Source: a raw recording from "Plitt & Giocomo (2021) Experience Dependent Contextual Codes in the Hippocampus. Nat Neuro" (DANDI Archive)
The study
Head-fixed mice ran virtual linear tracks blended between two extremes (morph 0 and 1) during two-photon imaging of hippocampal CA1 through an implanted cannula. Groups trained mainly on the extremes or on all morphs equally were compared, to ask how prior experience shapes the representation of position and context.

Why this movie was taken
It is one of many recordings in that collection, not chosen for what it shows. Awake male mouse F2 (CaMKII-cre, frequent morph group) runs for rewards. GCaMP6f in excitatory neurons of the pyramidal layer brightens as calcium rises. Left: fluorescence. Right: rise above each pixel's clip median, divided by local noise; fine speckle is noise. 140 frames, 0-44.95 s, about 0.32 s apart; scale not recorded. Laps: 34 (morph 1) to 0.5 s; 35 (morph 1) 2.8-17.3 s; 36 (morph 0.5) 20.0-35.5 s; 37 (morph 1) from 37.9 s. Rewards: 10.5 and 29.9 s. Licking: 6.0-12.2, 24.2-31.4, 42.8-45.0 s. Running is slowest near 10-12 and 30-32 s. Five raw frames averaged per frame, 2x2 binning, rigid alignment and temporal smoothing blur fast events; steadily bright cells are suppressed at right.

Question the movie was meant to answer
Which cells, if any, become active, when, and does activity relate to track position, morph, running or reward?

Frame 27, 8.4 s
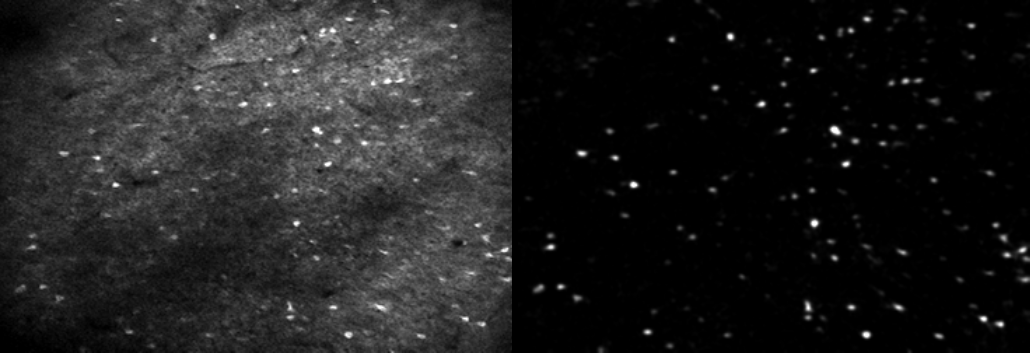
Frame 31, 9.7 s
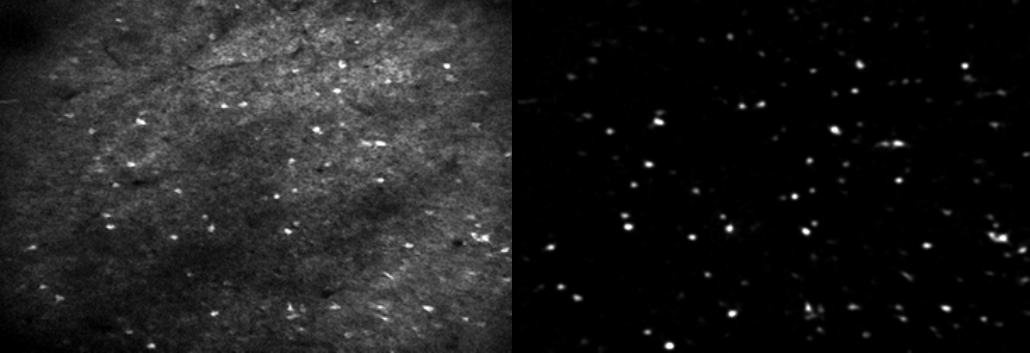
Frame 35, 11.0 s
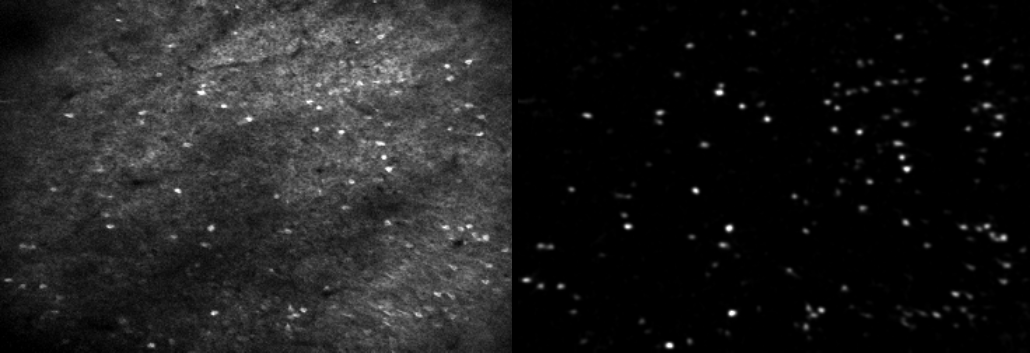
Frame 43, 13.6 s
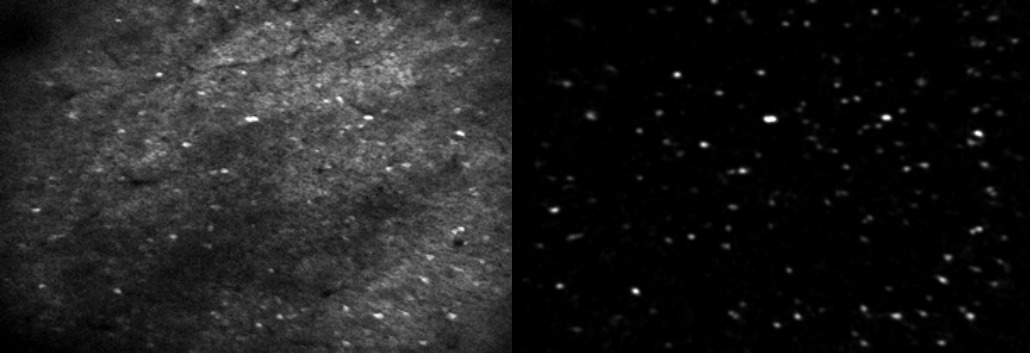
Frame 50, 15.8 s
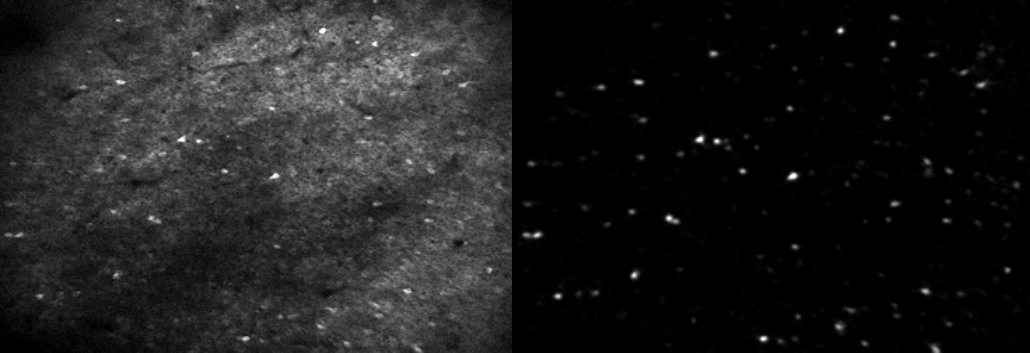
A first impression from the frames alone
Two nearby cells fire together on the approach in both morph 1 laps, shifted forward together along the track, and are not seen in the morph 0.5 lap. Seen: both somata are bright at 8.4-8.7 s (lap 35), and signals return at both places at 45.0 s (lap 37). The lower signal looks less compact the second time. They are not apparent at these places in the sampled lap 36 approach frames (24.3-29.4 s). From the notes, cells of this group moved from about 250 cm to about 305-320 cm but kept a lag of about two seconds after lick onset. Inference: these cells may need both an approach or licking phase and morph 1, rather than track position alone. Lick onset in lap 36 did not bring them back, so licking alone is not enough. Known CA1 place, reward-approach and context coding could combine to give this. A joint shift of two neighbours would be more informative than two independent drifts, but there are only three laps.

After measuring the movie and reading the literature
Two shifting memory-area cells: chance not excluded
In a mouse running virtual laps, one bright memory-area cell lit up on the approach in both laps with the same scenery, further along the second time; its neighbour's return is blurred by other signals, a distant cell fits as well, and three laps cannot separate this from chance.

First, what cannot be tested: the claim needs many laps of each morph and the reward position of lap 37. The clip has two morph 1 laps, one cut off, and one morph 0.5 lap. The conclusion is therefore that the interpretation cannot be decided.

CA1 cells fire at particular places but unreliably from lap to lap, and some follow the goal instead. The reader saw two neighbours fire together on the approach in both morph 1 laps, later along the track the second time.

The upper cell does this. It rises at 228 cm in lap 35 and 291 cm in lap 37, with a well-kept footprint (0.91), and is flat in lap 36. In lap 35 a second body touches it and does not return.

The lower cell is uncertain. A compact spot at 8.4 s becomes a multi-lobed patch at 45 s, with lobes absent before. Unmixing allows the original cell a share (R2 0.926 with it, 0.769 without), but a plain blob does nearly as well (0.903). Binning and a single optical plane could merge several cells here.

Being neighbours is not required: a cell 141 px away does the same, at 229 then 285 cm. Nearby pairs do share shifts slightly more than expected between laps 35 and 37 (2 of 27 pairs, P=0.056; median difference P=0.04), which goes against my reading. Neither appears between laps 35 and 36 (0 of 81) or reaches significance between 36 and 37 (1 of 12). In another session of this field the two sites are active at unrelated times, if they are the same cells.

Chance remains a serious rival. Three sites match in lick-aligned time in both morph 1 laps, against 1.61 expected (P=0.22); a looser threshold gives five against 2.11 (P=0.06). Lap 35 and the morph 0.5 lap match equally often (three, then five). Among cells repeating in laps 35 and 37, 29 of 42 are also quiet in lap 36, so one silent lap says little about context. The population match for this shift has P=0.003 in a window chosen afterwards but does not pass a scan over windows; the strongest scanned shift is backward. Most repeat firing stays near the same place above chance.

Seen: cells A1 and C repeat later along the track in two laps and are absent in one. Inferred only: goal reference, licking, morph. Goal-referenced CA1 cells are published (PMC12229899, PMC12229891), and neighbours were found no more alike than distant cells in freely moving mice (PMC12933062). The source paper could not be opened. The matched distance after lick onset, 66-67 cm for A1, is a lead for full-session traces.

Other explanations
1. A1 and C, perhaps B, are a small scattered goal- or approach-referenced set: about 30%. For: 66-67, 60-68 and 67-77 cm after lick onset in both laps; good footprints for A1 and C. Against: all are silent after lick onset in lap 36; lap 37's reward is outside the clip, so distance to reward cannot be tested.
2. A neighbour pair, A1 and B, with a genuinely local joint shift: about 10%. For: onsets 0.01 s apart in lap 35 and the weak near-pair statistics of a check. Against: 0.29 s and 11 cm apart in lap 37, C matches A1 from 141 px, no near-pair effect in other lap pairs, and unrelated timing at these sites in the other session.
3. Morph 1 selectivity of A1 and C: about 30%, not exclusive of the above; it rests on one morph 0.5 lap.
4. B itself contributes to the 45 s patch, with other cells or processes: about 65% (unmixing). It is not proved, because a plain blob fits nearly as well.
5. Artefact. Motion, duplicated frames and display scaling do not explain A1 or C (left panel). Averaging five raw frames and smoothing blur onsets to about 0.3-0.6 s, so the small lag differences and 'simultaneous' onset are not resolved. Single-plane projection and 2x2 binning can merge neighbouring or out-of-plane cells, and probably do so at B and at the upper doublet. The 45 s excerpt cuts lap 37 and supplies only three laps.

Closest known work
Nearest opened: PMC12229899 (passages), same laboratory, similar 450 cm virtual track: a CA1 subpopulation moves its fields with reward, without reliable anatomical bias. Same: field moves along the track. Differs: many trials and a moved hidden reward zone.
PMC12229891 (opened): 24.4% space-referenced, 30.7% goal-referenced, 44.9% intermediate shifts. Differs: treadmill, whole sessions.
PMC12933062 (opened): neighbouring place cells no more alike than distant ones; earlier near-neighbour similarity might reflect bleed-through. Differs: freely moving mice; lap-by-lap shared shifts not tested in the passages read.
PMC9065029 (opened): heterogeneous tuning changes across morphed shapes. Differs: geometry, days.
PMC8137926 (abstract only): trial-to-trial CA1 shifts, backward.
PMC8893323: source, not accessible.
What would be left as new: a lap-by-lap shift shared by neighbours and limited to one context. The data do not establish it.

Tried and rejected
Tests the claim needs but that cannot be run here: lap-by-lap traces of A1, B and C over the whole session (many morph 1 and 0.5 laps, including jittered morph values if used), and alignment to reward, because lap 37's reward is outside the clip.
Withdrawn: I earlier suggested that duplicate sites inflated the near-pair count. After merging sites within 8 px it is still 2. I also withdraw the argument that the population match fails because it vanishes when these sites are removed: same-place matches vanish too when their top 4 contributors are removed (0.139 to 0.014; 0.146 to 0.011), so that test does not discriminate.
Other results: distance against shift difference, rho 0.04. The strongest off-diagonal match in the scan (lap 35 at 120-160 cm to lap 37 at 80-120 cm, r=0.132, scan P=0.035) is a backward move, so forward movement is not general. A script stopped before the sixth movie; redone, it had 1 repeating cell between laps 97 and 98.

